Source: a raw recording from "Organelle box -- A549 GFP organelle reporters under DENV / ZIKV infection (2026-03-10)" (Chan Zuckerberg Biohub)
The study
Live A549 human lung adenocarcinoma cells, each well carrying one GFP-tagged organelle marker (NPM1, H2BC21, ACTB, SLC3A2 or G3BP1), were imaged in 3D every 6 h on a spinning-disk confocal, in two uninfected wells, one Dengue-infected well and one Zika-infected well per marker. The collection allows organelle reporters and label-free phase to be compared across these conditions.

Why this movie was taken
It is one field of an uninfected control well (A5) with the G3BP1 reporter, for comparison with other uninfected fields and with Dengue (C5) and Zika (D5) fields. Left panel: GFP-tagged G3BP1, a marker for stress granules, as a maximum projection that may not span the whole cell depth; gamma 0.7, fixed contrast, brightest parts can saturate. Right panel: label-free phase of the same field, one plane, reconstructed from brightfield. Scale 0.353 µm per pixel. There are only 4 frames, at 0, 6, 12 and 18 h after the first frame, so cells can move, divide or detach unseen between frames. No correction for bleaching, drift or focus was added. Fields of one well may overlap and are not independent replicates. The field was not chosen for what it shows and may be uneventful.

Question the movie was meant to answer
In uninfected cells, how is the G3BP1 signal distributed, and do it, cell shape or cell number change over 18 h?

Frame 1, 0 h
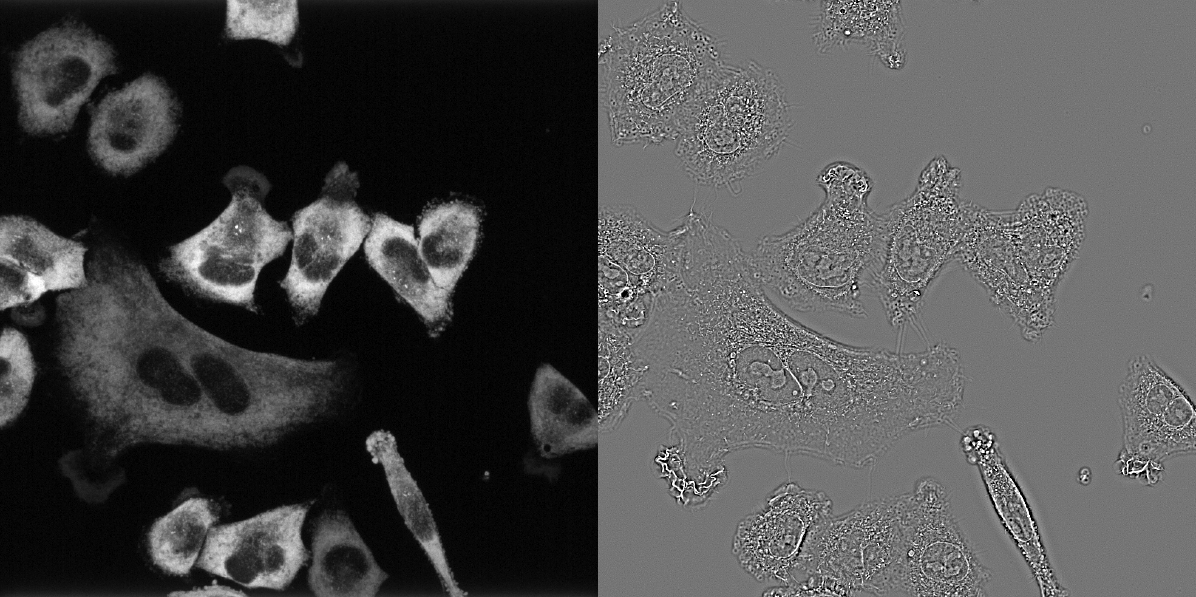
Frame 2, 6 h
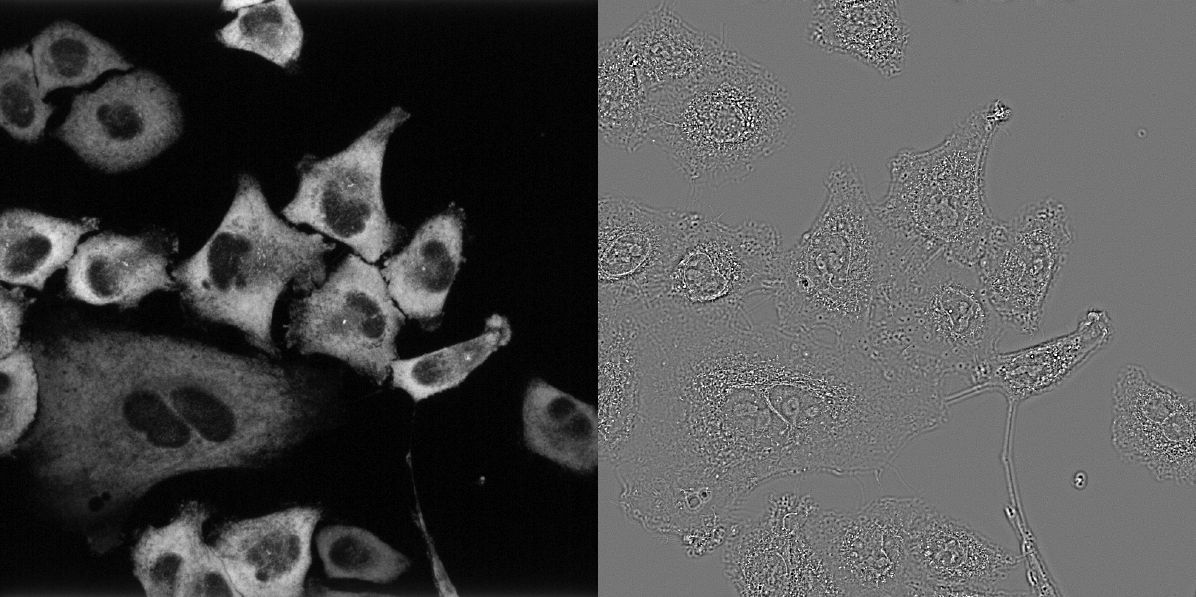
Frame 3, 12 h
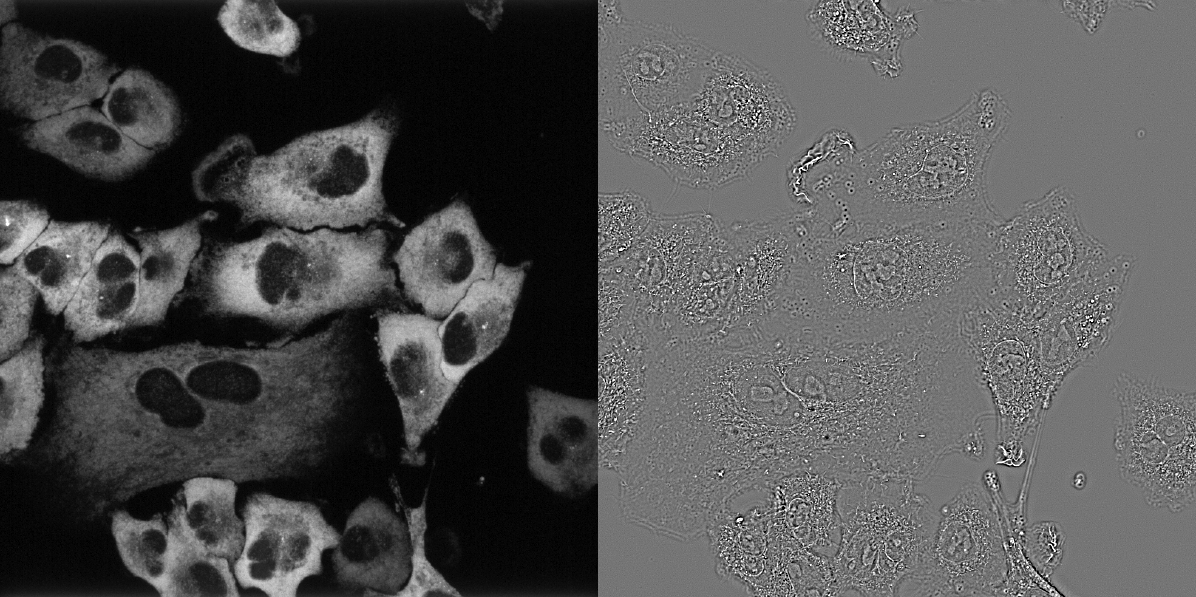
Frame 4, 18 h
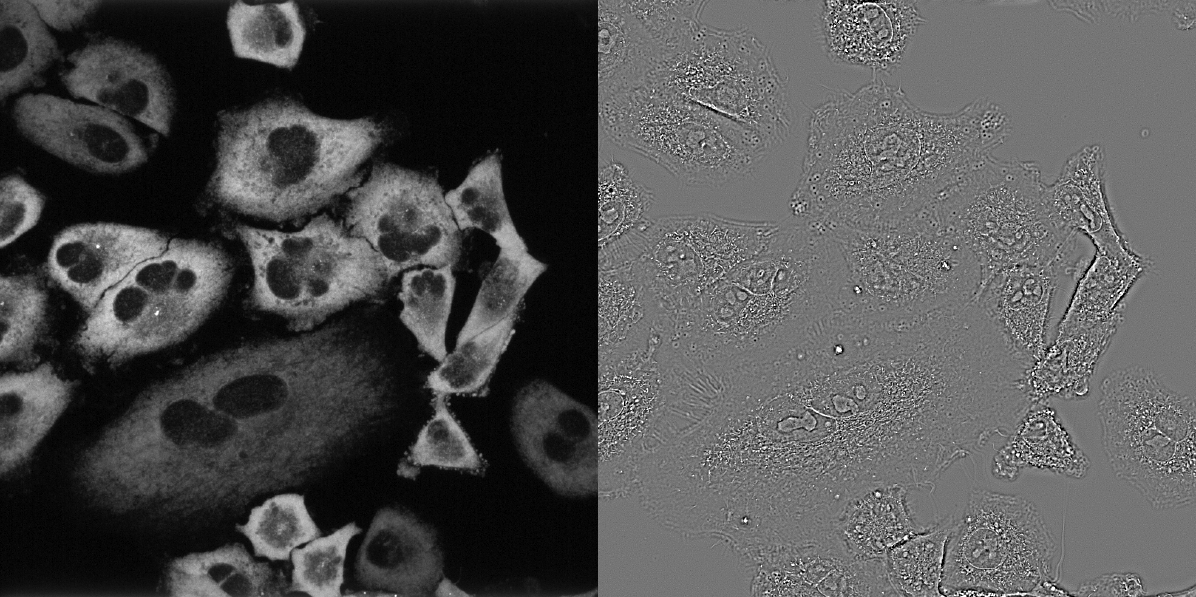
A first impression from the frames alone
A binucleate cell and its small neighbour appear to become one three-lobed cell, possibly after a multipolar division whose cleavage failed. Seen: at 6 h the nearest candidate cell in this row has one nucleus. At 12 h a binucleate cell abuts a small cell, their facing nuclei taper to the same border point, and phase shows a compact dense body there. At 18 h one cell with three nuclear lobes and no internal border lies in that place, with an area close to the two earlier cells combined (earlier measurement, about 1,190 versus 1,070 µm²). Inference: a bridged division regressed. Three nuclear bodies split two to one would fit a multipolar mitosis with incomplete cytokinesis better than an ordinary bipolar division. Fusion of two independent cells, a lobulated single nucleus, or departure of the small cell with spreading of the other remain possible. If confirmed, this is a live route to multinucleation in an uninfected reporter line, which matters when multinucleate cells are scored in infected wells.

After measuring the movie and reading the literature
Two neighbouring cells probably became one, unseen
In one uninfected lung-cancer field, a two-nucleus cell and its small one-nucleus neighbour were replaced six hours later by what looks like a single three-nucleus cell of about their combined size; the joining itself was not seen, and a hidden border between two cells cannot be excluded.

First, what is missing. Joining needs proof of continuous cytoplasm, and the division story needs a mitosis, a bridge and DNA or centrosome labels. None is in these movies: a GFP maximum projection, one phase plane and four frames 6 h apart. The evidence is one pair of cells.

What is seen: at 12 h a cell with two nuclei touches a small cell with one, with a visible line between; at 18 h one outline with three nuclear bodies lies there, around a single perinuclear zone, while the border to the left neighbour stays sharp. Of four touching pairs that I could follow by eye from 12 to 18 h, three kept their border and this one lost it. Area is 1278 µm² before and 1378 after, +8%; the neighbour grew 21%. For the binucleate cell alone to have spread, it would have had to nearly double. I put real joining at about 65%.

What counts against it: projection can hide a membrane. In another uninfected field a dim pair shows no border at 6 h and a clear one at 12 h. I ran a border scan with controls. By lower-quartile score the 18 h cell (4.40) sits among five single-cell controls (3.87-5.11), as a merged cell should; but the scan clearly finds only three of five visible borders, and by mean score the 18 h cell (8.14) lies above the controls (5.61-7.57). The smallest nuclear body also halves in measured area. So a hidden border keeps about 25%.

The route is inference. Nuclei facing a shared contact with a dense body fit a regressed, incomplete division, about 45%, but the body's contrast is matched at 91 places and the 6 h parent is unresolved. The multipolar version, about 15%, rests only on a two-to-one split; lobed and multiple nuclei are seen in every field opened, so three bodies need not mean three poles. Fusion of unrelated neighbours keeps about 20%.

Repeats: at most one loose candidate in five other movies, with area 28% over the sum. No rate can be given.

The record has no paper and does not mention this. The nearest paper opened, PMC4891019, filmed cytokinesis regression and multipolar division followed by daughter fusion in chrysotile-treated lung cancer cells. A staurosporine study reports polynucleated A549 in treated but not untreated cultures. What remains new is at most one unproven, spontaneous instance. The practical point stands without it: multinucleate-looking cells occur in the uninfected fields opened here, and should be counted in controls before being read as a viral effect.

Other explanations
1) Two cells still separate with a hidden membrane: about 25%. For: the dim pair in uninfected2_14 (border absent at 6 h, present at 12 h); scan misses 1 of 5 visible borders; mean ridge score 8.14 in B at 18 h. Against: sharp border to A in the same frame; nuclei share one perinuclear zone.
2) Fusion of unrelated neighbours: about 20%. For: indistinguishable at 6 h spacing; sisterhood not shown. Against: nuclei point at a common contact.
3) Multipolar mitosis with failed cleavage (first reader's version): about 15%, a subset of the 45% regression route. For: nuclear bodies split two to one. Against: no spindle, mitotic figure, DNA or centrosome seen; lobed and multiple nuclei are common by eye in every field, so three bodies do not imply three poles.
4) B2 left or detached and B1 spread with a lobulated nucleus: about 8%. Against: needs 1.94-fold growth while A grew 1.21-fold, plus a third body by coincidence.
5) Drift, duplicate frame or saturation: about 2%. Projection is treated under rival 1.

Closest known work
Nearest opened: PMC4891019 (passages): chrysotile-treated LC-HK2 lung cancer and RPE-1 cells; time-lapse of cytokinesis regression after hours with a midbody giving binucleate cells, and multipolar divisions into 2-4 daughters followed by fusion into bi- or multinucleate cells. Same: the whole proposed sequence. Differs: fibre-treated, other line, division and midbody seen directly.
PMC3071733 (opened, passages): chrysotile-treated HK2 lung cancer cells; daughters of multipolar mitosis fuse in telophase or cytokinesis. Differs likewise.
PMC6721694 (opened, passages): heat-stressed MGC-803 and MCF-7; cytokinesis failure and cell fusion filmed. Differs: heat, other lines.
PMC2289843 (opened, passages): multipolar mitoses in HEK293, WiT49, SW480. Re-merging not covered in the passages read.
PMC6199859 (opened, passages): A549; polynucleated giant cells in staurosporine-treated but not untreated cultures. No regression event in the passages read.
Abstracts only, not opened: PMC4910772, PMC5438690, PMC9957731, PMC2669054.
Left as new: only a possible spontaneous, untreated instance in an A549 reporter line, n = 1 and unproven.

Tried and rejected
First watershed leaked across cells and was discarded. First border-notch profile was invalid next to nuclei. Hand-picked ridge paths overlapped with cytoplasm nulls. Automatic border scan with 5 positive and 5 negative controls: B at 18 h falls in the negative range by lower quartile but above it by mean, and the scan has weak power, so it does not settle the matter. Dense-body contrast: not specific. GFP sum as a mass test: mostly area in a maximum projection. 6 h parent: not resolved. Phase line between the 18 h nuclei as leftover membrane: not accepted, because the giant binucleate cell shows the same kind of line between its nuclei in all four frames.

